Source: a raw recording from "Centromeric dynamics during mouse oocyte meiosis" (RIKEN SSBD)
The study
A collection of confocal time-lapses of mouse oocytes in meiosis, on SUMO, PIAS ligases, Sgo2 and PP2A at centromeres, and on centromeric cohesion.

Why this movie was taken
It is one of several recordings of oocytes expressing mNeonGreen-PIAS(dn)-Rec8f(nc)-CENP-C, a dominant-negative PIAS tethered to kinetochores through what is, by its name, a non-cleavable Rec8 fragment. Companion recordings use a fragment that is, by its name, cleavable. Nobody chose this one for what it shows; it may be uneventful. Left panel: fluorescence, a maximum projection of 10 planes 2.6 µm apart; green is mNeonGreen on the fusion, magenta is H2B-mCherry (chromosomes). Depth is lost in this projection. Right panel: transmitted light, middle plane only. Field 30 µm, 0.119 µm per pixel. 147 frames, about 6.02 min apart, 0 to 879 min; the stage at the first frame is not recorded. 13 frames are missing and black. Jumps of the whole field are probably microscope re-centring. Images are smoothed, gamma 0.8, with one fixed contrast per channel for this movie, so a weak channel can show mostly background; bleaching is uncorrected.

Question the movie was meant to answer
Not stated; presumably, where is the fusion over time, and how do the chromosomes behave during meiosis when it is expressed?

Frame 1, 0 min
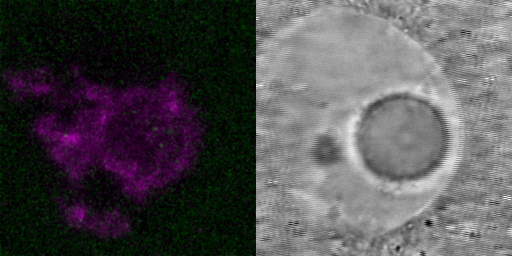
This is a fully grown mouse oocyte in prophase I. Its nucleus, the germinal vesicle, is intact: transmitted light shows a smooth envelope about 25 µm across, holding a nucleolus of roughly 10 µm and a smaller nucleolus-like body. Whether the oocyte has already been released from arrest cannot be told from this frame. H2B-mCherry shows the chromatin as uncondensed clouds, partly wrapped around the large nucleolus and partly spread through the nucleoplasm, with a few denser patches that are probably heterochromatin. No individual bivalents can be made out.

When arrest ends, Cdk1 activation normally breaks down the envelope and condenses the chromosomes, and a spindle assembles without centrosomes. Bivalents align over several hours, then separase cleaves Rec8 cohesin on the arms so that homologues part and a polar body forms. Sgo2-PP2A shields centromeric Rec8, keeping sister chromatids paired until meiosis II.

Here CENP-C should carry dominant-negative PIAS to the kinetochores, presumably to disturb local SUMO ligation. The non-cleavable Rec8 linker should keep it there through anaphase I, whereas the cleavable version could be released by separase.

The mNeonGreen fusion is weak but not absent: its faint diffuse signal is about half as strong over the chromatin as outside it, suggesting that the envelope keeps a cytoplasmic pool out of the nucleus. Only about three faint spots over the nuclear area rise above noise. They may be centromeres at the nucleolar surface, but the projection cannot settle their depth.

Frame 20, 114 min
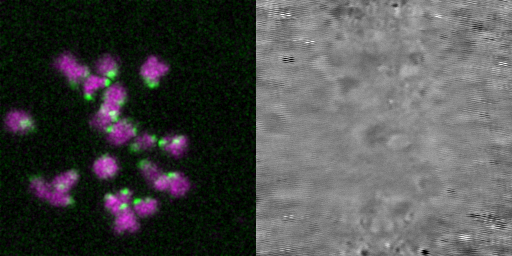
The oocyte has resumed meiosis. The nucleolus shrank to about 8 µm by 18 min, while chromatin drew into strands on and around it. The smooth envelope was still there at 18 min and gone at 24 min, so germinal vesicle breakdown fell between those frames; a small nucleolar remnant lasted until about 30 min.

The fusion reached the chromosomes just after breakdown: a few faint foci at 24 min, dozens of bright ones by 30-36 min, with a diffuse chromosomal haze that later faded. In a companion oocyte whose envelope broke down about 85 min later, foci appeared equally late, within two or three frames of breakdown. Loading therefore follows breakdown rather than time in culture. Breakdown probably gave the cytoplasmic pool access to centromeres, or Cdk1 activity promoted CENP-C binding; rapid synthesis is unlikely.

The chromosomes condensed as a clump, then separated into compact bivalents by 60 min. Many carry foci at their ends, as expected of telocentric mouse homologues; one curved bivalent at 60 min has a focus at each tip. By 114 min they have dispersed from about 17 to 21 µm without forming a plate. This fits early prometaphase, with the unlabelled spindle probably pushing them outward, and is not yet evidence of a defect.

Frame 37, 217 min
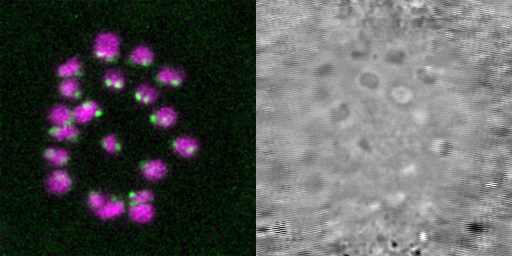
The bivalents are organising into what looks like a prometaphase belt, roughly 3 h after envelope breakdown. Until about 199 min they kept regrouping in loose clusters, with one lying well outside the rest until at least 187 min. By 217 min they have spaced themselves into an open ring of about 18 by 22 µm with a few inside it. About 19 or 20 bodies can be counted, matching the expected 20 bivalents, so homologues still appear paired.

Many bivalents now also show as round bodies in the single transmitted-light plane, far more than before. They therefore probably lie in a shallow layer, seen nearly along the spindle axis; oocyte rotation could contribute.

The fusion stays at chromosome ends, and many of its foci point toward the ring's interior. In normal oocytes, microtubules and chromokinesins push arms outward while kinetochores face the spindle; the same is probably happening here. The spread has not grown overall, and the tethered PIAS mutant has not visibly blocked this step.

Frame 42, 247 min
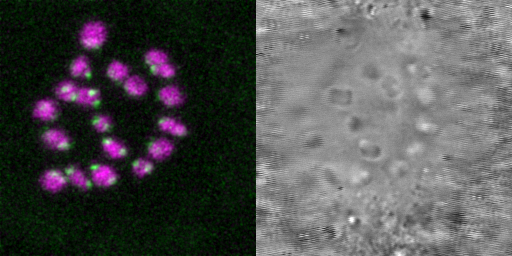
The oocyte remains in prometaphase, about 3.5 h after envelope breakdown: the belt persists while individual bivalents are repositioned, and no compact plate forms. About 19 or 20 bodies are still present, with no sign that homologues are parting.

The ring stays about 18 µm wide, while one bivalent stands apart at its edge. Between 235 and 247 min another appears to leave the opposite rim and move about 2 µm inward, joining the small central bivalent. In normal oocytes, kinetochore-microtubule attachments draw bivalents from the belt into the spindle; this may be an early case, although one move is weak evidence. That bivalent carries a focus at each end, so its homologous kinetochores face opposite ways in projection, but biorientation needs spindle evidence.

Interior bivalents are sharp in transmitted light, whereas those along one side look bright and blurred, so the belt is probably tilted through the section.

The fusion remains at chromosome ends, often facing inward; its fluctuating brightness shows no clear loss from kinetochores.

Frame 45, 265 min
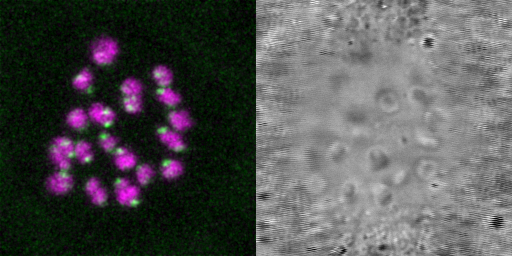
The oocyte is still in prometaphase, repositioning intact bivalents without tightening them into a plate. The belt remains about 17 to 18 µm across, with the same bivalent standing apart at its edge.

The body on the rim that lengthens by 253 min resolves at 259 min into two, about 2 µm apart. These are more likely two overlapping bivalents separating than homologues parting, because the count then reaches 20, a full set; at 265 min the outer one overlaps a neighbour again. The bivalent that moved inward earlier has stayed inside. By 265 min it lies in a loose diagonal row with the small central bivalent and one near the rim. Microtubules are probably gathering them, but such spacing has fluctuated before.

The fusion stays at kinetochores. One neighbouring pair shows almost no foci at 247 min yet two each at 259 min; with planes 2.6 µm apart, this probably reflects bivalents turning or shifting in depth, not new binding.

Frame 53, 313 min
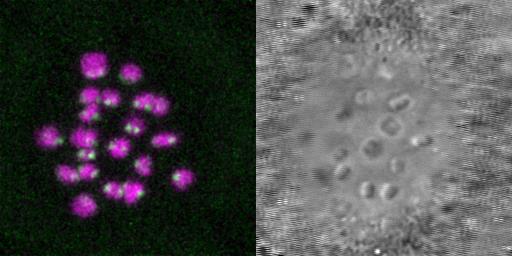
The oocyte remains in prometaphase nearly 5 h after envelope breakdown, but the belt is losing its open-ring form as intact bivalents redistribute. All 20 bodies can be counted at 313 min, so anaphase has not begun. The lower of two touching bivalents near the rim separates by 271 min, moves inward by 283 min and stays there. Another remains well out to one side, and the group still spans about 19 µm, so the filling-in is not overall compaction. Between 307 and 313 min the whole group also turns by about 10° in the image plane, so the spindle or oocyte is rotating and a changed viewing angle could contribute as much as early congression.

The diagonal row noted at 265 min breaks up, so it was a passing arrangement. Its small bivalent moves away, and the line joining its two foci keeps changing direction. Its kinetochore attachments are probably still being remodelled, although the rotation accounts for part of this.

Fusion foci persist and increasingly overlie chromosomes, probably through tilting. Normal oocytes often have a tighter plate by now, but timing varies and only controls could establish a PIAS-related delay.

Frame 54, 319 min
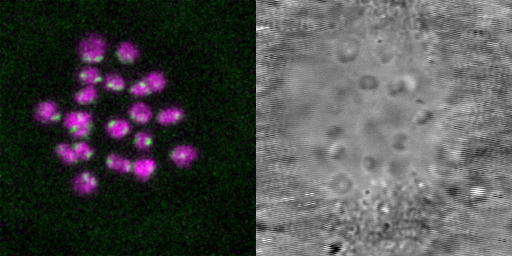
The oocyte is still in prometaphase, about 5 h after envelope breakdown, with intact bivalents being reoriented but not gathered into a plate. The group shifts together by about 2.4 µm, probably re-centring or oocyte drift, and its width hardly changes. Nineteen bodies are distinct because the small bivalent now overlaps a larger neighbour, whose outline gains an extra lobe, so no homologues appear to have parted.

Relative movements are modest: two interior bivalents come about 1.4 µm closer together. Another, near the lower rim, lengthens, its two end foci going from roughly 1.7 to 2.3 µm apart. Microtubule tension on opposed kinetochores could stretch it, but tilting into the image plane is as likely.

The fusion fades on one interior bivalent while paired foci emerge on two others. A different set of chromosomes now lies in the transmitted-light plane, so changed depth or tilt explains this better than PIAS-fusion loss or recruitment.

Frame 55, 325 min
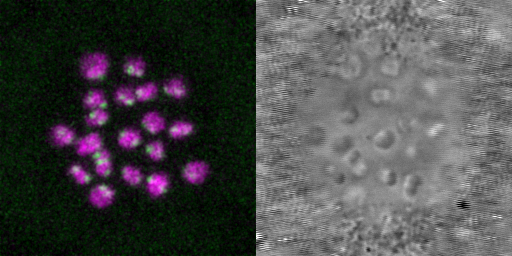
The oocyte remains in prometaphase, with intact bivalents changing neighbours and turning rather than congressing. The group shifts about 2 µm as a whole, probably through re-centring or drift, but its span stays near 18 µm. About 20 bodies can be counted, so homologues still appear paired.

Two overlapping bivalents near the rim part from about 1.9 to 3.4 µm, and the inner one now touches its other neighbour. On the opposite side, the small bivalent appears to leave the larger one it overlapped and meet another, which has moved away from its former partner. Microtubules are probably still repositioning these chromosomes, although 6 min sampling and projection hide their paths.

The bivalent that lengthened by 319 min is compact again, favouring tilt over sustained tension. On a small interior bivalent, the brighter fusion focus switches sides, consistent with turning or changed depth. Fusion foci persist elsewhere, giving no evidence of general loss from kinetochores.

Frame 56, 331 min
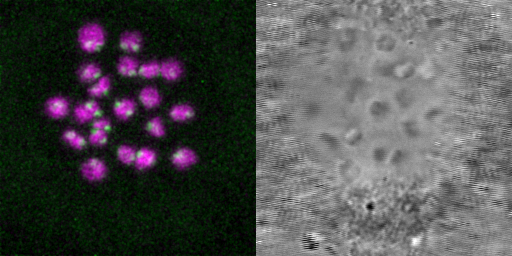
The oocyte stays in prometaphase. Some bivalents change neighbours and turn, but the group as a whole rotates slightly and does not congress. After allowing for a shared shift of about 3 µm, probably re-centring or drift, bivalents on one flank move about 1 µm one way and several on the other flank move the opposite way. This fits a few degrees of in-plane rotation, possibly of the spindle or whole oocyte. About 20 bodies remain, spread across roughly 18 µm, so homologues still appear paired.

Local movement adds to the rotation. Two neighbouring pairs, one near the top and one near the lower rim, close from about 3.3 to 2.4 µm and now touch. Similar contacts have come and gone before, so they are not yet evidence of congression.

One bivalent near the ring's inner side turns oblique, and fusion foci appear on a larger bivalent that showed none clearly before, while those on a rim bivalent fade. Changed orientation or depth probably explains both, rather than PIAS-fusion recruitment or loss.

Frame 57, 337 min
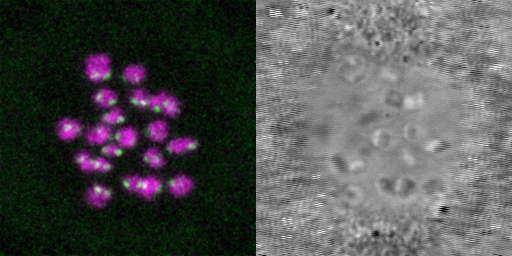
The oocyte is still in prometaphase, more than 5 h after envelope breakdown, and its belt turns again and narrows slightly without forming a plate. Once a shared shift of about 3.5 µm is removed, probably re-centring or drift, the two flanks move about 0.8 µm in opposite directions and also draw inward. The belt goes from about 15 to 13 µm across that axis between chromosome centres, yet barely changes along the other. Spindle rotation or tilt explains this at least as well as early compaction.

About 20 bodies remain, so homologues still appear paired. The small bivalent separates from its touching partner, which meets the adjacent rim bivalent instead, while two upper bivalents now overlap.

One rim bivalent lengthens, its tip foci parting from roughly 1.6 to 2.4 µm; an earlier lengthening reversed within 6 min, so this may be tilt rather than tension. Several rim bivalents carry both fusion foci on their inward side, consistent with kinetochores facing the spindle but not showing biorientation.

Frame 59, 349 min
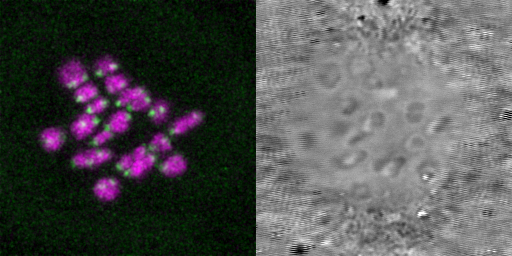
The oocyte is still in prometaphase, but its bivalents now give the clearest sign so far of biorientation. By 349 min, many carry fusion foci at opposite ends along nearly the same oblique axis, and several look drawn out along it, including the rod-like one on the flank, now about 4 µm long. Opposed kinetochores pulled toward the two spindle poles would produce this shared direction; individual tilting would not readily do so. The spindle, though unlabelled, probably lies along that axis.

The group also turns about 15° in-plane over 12 min, in the same sense at its top and flanks, while the small central bivalent turns more, roughly 35 to 40°. Spindle rotation, with its axis tilting into the image plane, could reveal biorientation already present, so attachments need not have changed now.

Congression remains incomplete: chromosome centres still spread about 15 µm along the presumed axis. About 20 bodies, some overlapping, suggest homologues remain paired. Foci that dimmed on several bivalents at 343 min are visible again, so the fusion was not lost.

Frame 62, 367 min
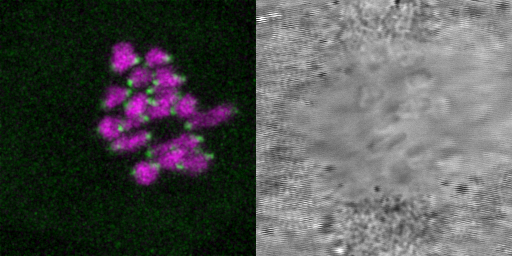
The spindle is probably rotating so that its pole-to-pole axis lies more nearly in the image plane, turning the chromosome layer toward edge-on. Along the shared axis of the kinetochore pairs, the group narrows by about a fifth edge to edge, from 17.5 to 14 µm, in even steps between 349 and 361 min, while staying about 17.5 µm across it. Bivalents also overlap more, and far fewer show clearly in transmitted light, as expected if the layer now runs through depth. Some congression may contribute, but it would not by itself explain these losses. Part of the spread I called incomplete congression at 349 min was therefore probably an oblique view of the belt.

Fusion foci now sit at opposite ends of many bivalents, strengthening the case for biorientation. The rod-like flank bivalent goes from about 4 to 6 µm between end foci, mostly after 361 min. Tension, tilt or an overlapping neighbour could explain this. Overlap prevents a reliable count, but no two separating sets appear, so anaphase has not visibly begun.

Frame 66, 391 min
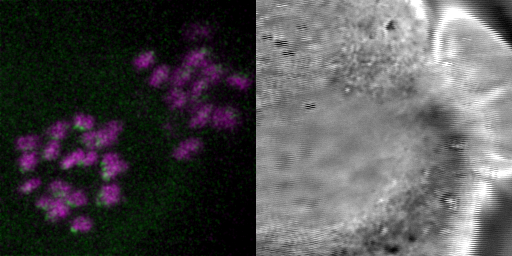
The oocyte has entered anaphase I, roughly 6 h after envelope breakdown: homologues parted between 385 and 391 min, probably through separase cleavage of arm cohesin. Until 385 min the bivalents became parallel, stretched rods with fusion foci at opposite ends, and transmitted light shows fibrous striations along the same oblique axis by 373-379 min, supporting the inferred spindle direction. By 391 min two sets lie about 17 µm apart along it, so separation was fast. Spindle elongation probably contributed.

The outer set lies beside or within a cortical bulge, probably the forming polar body. About 17 or 18 bodies are distinguishable in the inner set and 12 or 13 in the blurrier outer one, too uncertain to call missegregation.

Fusion foci persist on both sets, several leading poleward, but at about half their 367 min brightness. The fall began by 373 min, before the sets parted, and H2B drops by only a third, so depth explains part of it. Foci had also faded slowly since about 180 min while H2B held steady, as in companion oocytes, which could be bleaching. Companions with the cleavable version keep dim foci through anaphase I too, so persistence alone does not show that the linker resists separase.

My 313 min suggestion of delay looks weaker: two cleavable-fusion oocytes took about 6.5 to 7 h from the appearance of foci to anaphase.

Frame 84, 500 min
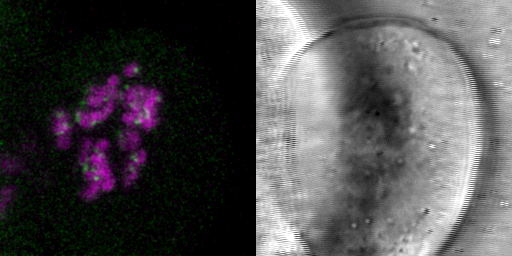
The dividing oocyte has probably extruded a polar body, and the view now seems to follow the set inside it. A fold marks one flank at 397 min, and by 403 min notches on both flanks bound a rounded bulge about 22 µm across that holds the chromosomes, so the cytokinetic furrow is cutting in within 20 min of anaphase. The bulge is too strongly curved to be a normal oocyte of 70 to 80 µm, and a brighter neighbour stays pressed against it, with deep clefts between them by 464 min; completion of cytokinesis is not visible. Faint H2B near the field edge at 482 and 500 min could be the oocyte's own set.

The followed chromosomes pack into a curved band by 409 min, split into two linked clumps, regroup at 464 min, string out again at 476 min, then loosen by 500 min, staying condensed without a stable plate. Weak or disorganised spindle forces in a polar body could explain this; it is not evidence of a metaphase II defect.

Fusion foci remain clear about two hours after anaphase. H2B is back to its pre-anaphase level at 421-451 min, but the foci stay at little more than half of theirs, so depth alone does not explain the dimming. Companions with the cleavable fusion also keep foci this long, so the foci do not test the linker.

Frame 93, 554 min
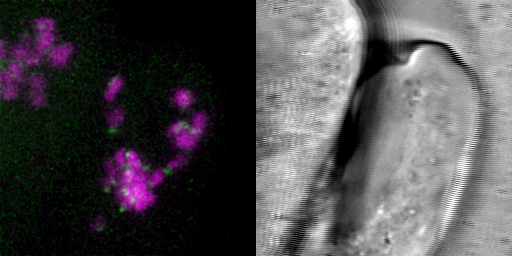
The two products of meiosis I now look like separate cells, each with condensed chromosomes. A dark cleft deepens between them from 518 min, and the set at the field edge comes into view within the large neighbour. This strengthens the reading of that cell as the oocyte and the followed cell as its polar body. The polar body's visible width falls from about 23 to 16 µm, probably through deformation against the oocyte or turning, and its tip dents by 554 min.

The polar body's chromosomes regroup quickly until about 536 min, forming a curved band, then a dense clump with a few outliers. That layout then largely persists, so the forces moving them have probably weakened. Two outlying bodies that merge at 536 min separate again by 542 min, so this need not be sister separation.

The fusion persists there as foci. The oocyte's chromosomes look loosely scattered with few clear foci, but depth and cropping prevent judging fusion loss or metaphase II alignment.

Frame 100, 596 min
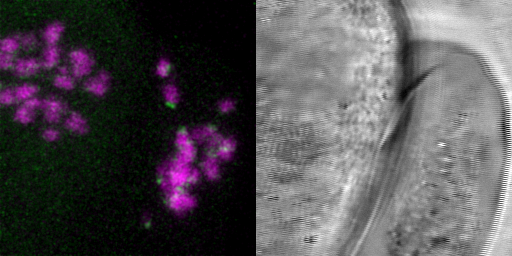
[596 min] The oocyte's retained chromosomes are now well enough in view to be judged: about 3.4 h after anaphase onset they remain condensed, as expected if it has not formed an interphase nucleus. At least 14 or 15 bodies spread over roughly 13 µm, without a bar-like plate. They could be unaligned, or a metaphase II plate seen nearly face-on.

Few clear fusion foci mark them, while polar-body chromosomes keep bright ones. The oocyte may hold less fusion at kinetochores, but greater depth and its higher diffuse signal could hide weak foci.

The polar body loses its tip dent by 566 min and settles against the oocyte as the cleft narrows, mostly between 578 and 596 min. Inside, a side group closes from about 9 to 6 µm from the main clump, and a body at its edge resolves into two by 566 min, later about 4.5 µm apart. Overlapping chromosomes coming apart is likelier than sister separation. I called this layout persistent too soon; residual microtubules or cell deformation could be moving it.

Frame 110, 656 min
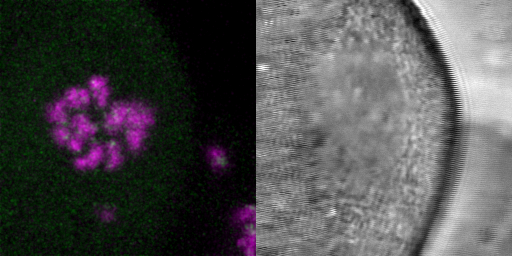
The oocyte is probably holding its chromosomes in a metaphase II-like arrangement seen nearly along the spindle axis, about 4.5 h after anaphase I began. Recentring or drift brings the whole set into view. Until 644 min it is a loose ring about 13 by 14 µm; by 656 min a lower group closes in, leaving a rosette about 13 by 11.5 µm. A companion oocyte with the same fusion shows a similar ring that turns into a narrow bar, as a plate viewed face-on then edge-on would. The rosette lies some 5 µm from the cortex facing the polar body, overlapped by a smoother, granule-poor zone that could be the spindle. Congression or a change in tilt could have tightened it. One dimmer body, about 2 µm from the group at 644 min, stands about 5 µm outside at 650 and 656 min, possibly an unaligned chromosome being drawn out, or one deeper in the cell.

Faint fusion foci now mark several oocyte chromosomes, so weak retention is likelier than complete loss.

In the polar body, two side bodies draw from about 3 to 2 µm apart and appear as one by 656 min, which argues against permanent separation, though turning could hide one. The main clump leaves the field with the shift.

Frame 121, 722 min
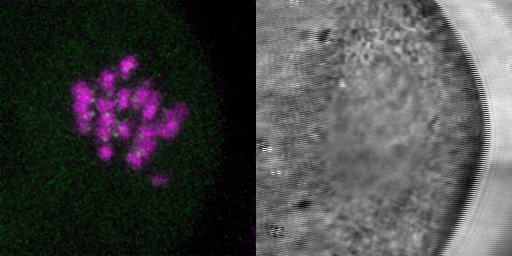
The oocyte's chromosomes remain condensed and keep rearranging about 5.5 h after anaphase I began, without presenting an edge-on metaphase II plate. The rosette opens into separate groups by 668 min. Its members then keep changing neighbours, and the group measures about 16 by 12 µm at 686 min and 14 µm in both directions at 722 min, so the tightening at 656 min was transient. Its narrowest width never falls below about 10.5 µm. In another study of mouse oocytes, chromosomes congressed within about 2.5 h of anaphase I onset (PMC6680117), so a lasting prometaphase II with weak or changing kinetochore attachments is possible. A plate kept nearly face-on by the spindle's direction, and turning in place, is not excluded.

The dim outlying body draws in from about 4 µm at 662 min to join the group by 674 min. One stands out again, by about 2 to 3.5 µm, at 698, 716 and 722 min, so it may be joining and leaving the group or changing depth. At 710 min roughly 18 to 20 bodies stand apart, close to 20 sister pairs, with no sign of wholesale sister separation.

Weak fusion foci persist, many between chromosomes in the interior. A smoother, granule-poor zone still overlies the group, supporting a spindle there. Without controls, the instability cannot be attributed to tethered PIAS.

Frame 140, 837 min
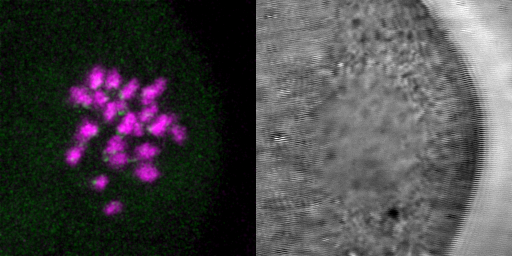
The oocyte still shows no edge-on metaphase II plate about 7.5 h after anaphase I began, and single chromosomes repeatedly leave and rejoin the main group. The group is about 14 µm across at 741-783 min, clusters unevenly and spreads to roughly 16.5 by 15 µm at 801 min, then spaces out again. About 20 bodies can be distinguished at 837 min, arguing against wholesale sister separation.

One body lies beyond the group's cortical side at 783 min. At 789 min it is still there while another stands out on the opposite side, so these are two chromosomes, not one carried around by a turning group. The second moves away, its gap from the group growing from about 2.5 to 7.5 µm by 801 min. Two bodies stand outside at 807 min, and by 837 min the outermost is about 3 µm from its nearest neighbour. Depth changes alone cannot explain such sideways displacement, so my 722 min depth-only alternative now looks weak. Unstable kinetochore attachments probably contribute.

Weak fusion foci persist at chromosome ends and between chromosomes, so some tethered PIAS mutant is retained. A granule-poor zone still overlies them, probably the spindle region. Alignment would normally be complete by now, but a companion with the cleavable fusion also has chromosomes outside its metaphase II plate, so the fault is not specific to this linker and PIAS-free controls are needed.

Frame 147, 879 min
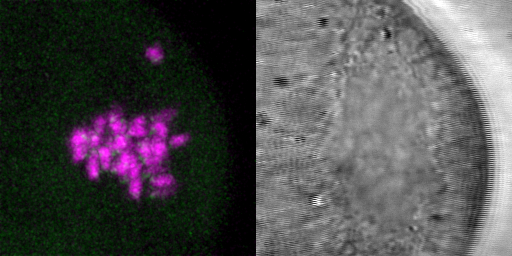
The oocyte ends the movie without having shown an edge-on metaphase II plate, about 8 h after anaphase I began. Its chromosomes crowd together by 873 min, partly filling the gaps seen at 867 min, and the lower outlier joins them. As it does so, another body apparently leaves the opposite edge, moving from about 2 to 6.5 µm from its nearest neighbour within 6 min and standing roughly 7 µm away at 879 min. Loss or change of a kinetochore attachment probably explains this, although group rotation or a body entering the imaged depth could add to it.

The granule-poor zone lengthens to about 18 µm roughly parallel to the cortex, with the isolated body near its end. If this zone marks the spindle, its axis may be tilting into view, leaving that chromosome near a pole. Turning could also make the group look tighter without true congression: at 879 min it is about 15 by 11.5 µm, still too broad for a plate seen edge-on.

Overlap prevents a reliable count, but no two separating sets appear. Weak fusion foci persist, supporting partial retention; tethered PIAS as the cause of misalignment remains untested here.

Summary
In meiosis I, the spindle biorients paired homologues and separase cuts their arm cohesion; shielded centromeric cohesin normally holds sisters together until meiosis II. This oocyte's germinal vesicle was intact at 0 min and broke down between 18 and 24 min; the fusion then appeared as chromosomal foci, faint at 24 min and bright by 36 min. By 217 min about 20 bivalents formed a prometaphase belt, which kept rearranging. At 349 min foci lay at opposite bivalent ends along a shared axis, indicating probable biorientation. As the spindle probably turned, the layer came nearer edge-on by 367 min.

Homologues parted between 385 and 391 min, roughly 6 h after breakdown; notches flanked the polar body by 403 min. By 554 min the two products looked like separate cells. From 596 min the oocyte's own condensed chromosomes could be judged. They formed a rosette at 656 min, reopened by 668 min and, despite about 20 bodies at 837 min, never presented an edge-on plate. Single chromosomes left and rejoined the group; at 879 min one stood about 7 µm from the rest.

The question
The movie answers the presumed question partly. The fusion is weak and mostly outside the nucleus at 0 min, then marks chromosome ends in meiosis I (313, 349 min), consistent with kinetochores. Foci fade by about a third from 180 to 367 min while H2B holds steady, then halve again through anaphase I. Foci persist on polar-body chromosomes (554 min) and more weakly on the oocyte's (656-879 min), so at least some outlasts separase activation. Oocytes with the cleavable fusion show a similar decline and keep foci of similar brightness, so these images do not show that the linker made the difference; bleaching and depth are uncorrected.

Bivalents biorient and homologues separate (349, 385-391 min), at about the same time as in cleavable-fusion companions, so expression did not block meiosis I. Missegregation cannot be scored. Meiosis II alignment looks unstable (668-879 min), without wholesale sister separation, but tethered PIAS as the cause remains untested.

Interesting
1. The oocyte's chromosomes regroup for hours, and at 789 min two stand out on opposite sides. Alignment normally takes about 2.5 h from anaphase I (PMC6680117). Kinetochore attachments or the spindle may be unstable; persistent PIAS mutant, imaging stress or spindle turning could contribute. I am fairly confident of the excursions, less so that the rest lack a plate, which could be lying face-on. A cleavable-fusion companion also has stray chromosomes in meiosis II, and one with this fusion does form a plate. Tubulin imaging and cold-stable microtubule assays, including PIAS-free and uninjected oocytes, would test this.

2. Fusion foci stand out about twice as strongly in the polar body as in the oocyte at 596 min, with H2B only slightly brighter there. The oocyte may exchange or lose kinetochore fusion into its larger cytoplasm, or depth and diffuse signal may hide it. Confidence is low. Depth-matched foci normalised to H2B, CREST staining after fixation, and photobleaching recovery in both cells would distinguish these.

3. Foci appear within minutes of envelope breakdown, and in a companion that broke down about 85 min later they appear equally late. With the fusion already in the cytoplasm at 0 min, loading probably awaits nuclear access or Cdk1 activity rather than synthesis. The timing is clear; the mechanism is a guess. Holding oocytes in prophase with milrinone, or blocking Cdk1 after breakdown, while following the fusion would help separate them.

